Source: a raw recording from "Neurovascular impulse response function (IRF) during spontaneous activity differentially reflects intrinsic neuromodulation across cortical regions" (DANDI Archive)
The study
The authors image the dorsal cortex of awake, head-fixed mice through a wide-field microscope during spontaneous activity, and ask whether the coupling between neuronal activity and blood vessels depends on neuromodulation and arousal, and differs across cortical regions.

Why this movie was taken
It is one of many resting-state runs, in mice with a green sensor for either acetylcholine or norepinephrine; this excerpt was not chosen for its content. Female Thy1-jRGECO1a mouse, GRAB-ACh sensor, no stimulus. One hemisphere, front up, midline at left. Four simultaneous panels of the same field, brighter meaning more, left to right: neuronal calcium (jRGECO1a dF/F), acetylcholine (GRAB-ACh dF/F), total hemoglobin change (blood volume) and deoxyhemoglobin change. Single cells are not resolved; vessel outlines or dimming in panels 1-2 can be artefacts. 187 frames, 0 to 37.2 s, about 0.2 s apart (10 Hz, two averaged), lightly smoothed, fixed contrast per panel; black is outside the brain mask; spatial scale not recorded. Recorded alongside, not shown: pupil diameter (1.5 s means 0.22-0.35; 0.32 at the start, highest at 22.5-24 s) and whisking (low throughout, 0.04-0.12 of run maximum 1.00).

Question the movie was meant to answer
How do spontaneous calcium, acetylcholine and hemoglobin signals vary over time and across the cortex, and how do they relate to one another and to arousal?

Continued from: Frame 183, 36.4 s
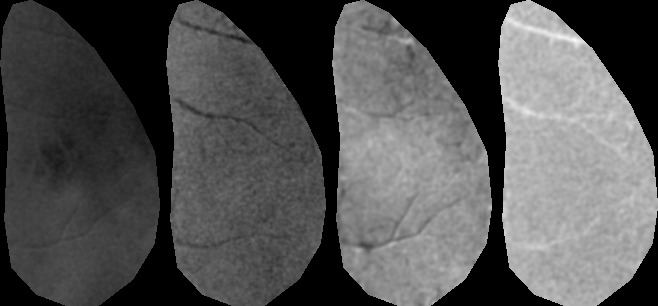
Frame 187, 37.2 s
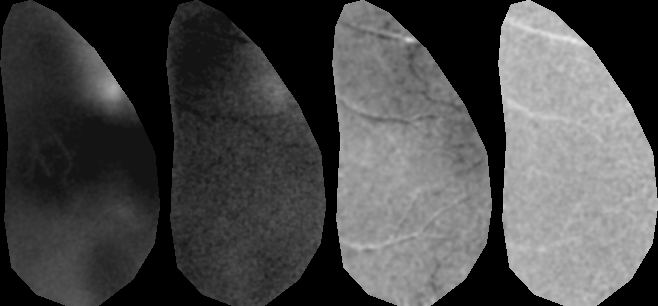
The cortex ends in low flow with acetylcholine withdrawn, as firing concentrates frontolaterally beside a silenced band. Calcium is low over most of the hemisphere from 36.4 s. Frontolateral neurons switch on weakly at 36.6 s and fire strongly by 37.2 s, while the medial patch and then the neighbouring central-lateral cortex fall silent by 37.0 s; inhibition or loss of shared input could explain that sharp border. Acetylcholine declines broadly and is lowest in medial frontal cortex at 37.2 s, without a blood rise large enough to explain it. A small acetylcholine spot overlaps the firing patch, suggesting local release, but jRGECO1a is known to contribute a few percent of the green channel in a microscope of this kind (PMC11177117), so crosstalk could account for part of it.

The large veins lose a little deoxyhemoglobin after 36.6 s while tissue stays raised, so extraction has stopped increasing rather than clearly eased, and frontolateral branches, probably arteries, still hold little blood. Blood volume has only recovered to about average by 36.8 s, so the 35.2 s burst brought no clear inflow wave. The recording stops before any dilation coupled to the final firing could be judged.

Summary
In this awake cortex, neurons fire in shifting regional patches, acetylcholine is released in bursts, and blood volume rises and falls over much of the hemisphere. Inflow waves recurred every few seconds, including near 1, 5, 7.5, 11, 14, 27.5, 30.4 and 34.4 s. Blood volume usually rose first; deoxyhemoglobin fell about 0.4 s later in tissue and then in the large veins, fitting oxygen-rich blood crossing capillaries before draining. When volume was low (9.8, 12.8-13.2, 25.0, 33 s), deoxyhemoglobin rose within about half a second, most in veins, probably because slower flow allowed greater oxygen extraction.

A medial patch, probably somatosensory, rose with nearly every frontal acetylcholine surge (including 1.6, 4.6, 7.6, 13.2, 17.2, 21.2, 29.8 and 35.2 s). Frontal and lateral neurons often fired while frontal acetylcholine was low (19.8, 27.0, 32.0 s). The largest episode combined broad acetylcholine, oxygenation at 21.2 s about as deep as at 7.6 s, peak medial firing at 22.0 s with strong posterior firing, and central then posterior dilation at 23-24 s. The movie ends with low flow, little frontal acetylcholine and focal frontolateral firing.

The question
The movie answers this partly. Calcium is patchy, acetylcholine is strongest frontally, and hemoglobin changes are often hemisphere-wide. Local coupling is supported: once the hemisphere average is removed, blood volume follows calcium by about 1 s frontally, 1.3 s medially and 1.6 s laterally (r 0.70, 0.66, 0.56), close to the 1.2 s lag at awake rest elsewhere (PMC7758068), though not detectably in posterior cortex as a whole. But inflow also reached quiet cortex (frontolateral at 5.2 s, most regions at 13.6 s), suggesting a shared drive or rebound. Many acetylcholine surges were followed by inflow, but mostly when volume was low, and low volume recovered almost as much without a surge; surges during high volume (1.6, 7.6, 11.4 s) brought none. The movie therefore gives no clear evidence that acetylcholine itself triggers inflow.

Arousal fits acetylcholine better than blood volume. In 1.5 s averages, frontal acetylcholine anticipates pupil size one step later (r 0.79; 0.66 without the largest episode) and varies with the slight whisking (r 0.68), whereas blood volume hardly follows the pupil. The large pupil at 0 s may reflect release before the recording. This is one 37 s clip, so cause cannot be assigned; hemoglobin absorption, and a small contribution of jRGECO1a to the green channel (PMC11177117), can distort the acetylcholine reading.

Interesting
1. Medial firing and frontal acetylcholine switch together without measurable delay (r 0.80, and about 0.9 in another clip of this mouse and one of another mouse), whereas frontal and lateral cortex take a larger share of activity when acetylcholine is low. The cortex may alternate between network states, perhaps through small movements. I am fairly sure of the pattern, less of its cause. Test by correlating regions across runs with body-movement video, then silencing basal forebrain cholinergic neurons.

2. The largest episode has two vascular phases: a hemisphere-wide volume rise at 20.8 s followed by deep oxygenation, then central arterial dilation at 23-24 s while frontal cortex loses blood despite the strongest acetylcholine. Frontal arteries may constrict, or blood may be redistributed toward the firing cortex. I am moderately sure of the timing, unsure of the mechanism. Test with laser speckle flow imaging, two-photon arteriole diameters and blood pressure.

3. Central cortex fell silent beside intense frontolateral firing at 37.0-37.2 s, suggesting lateral inhibition or withdrawn thalamic input. Confidence is low: it is one event at the end of the clip. Test by looking for repeats, recording interneurons and thalamic axons, and silencing the frontolateral focus.

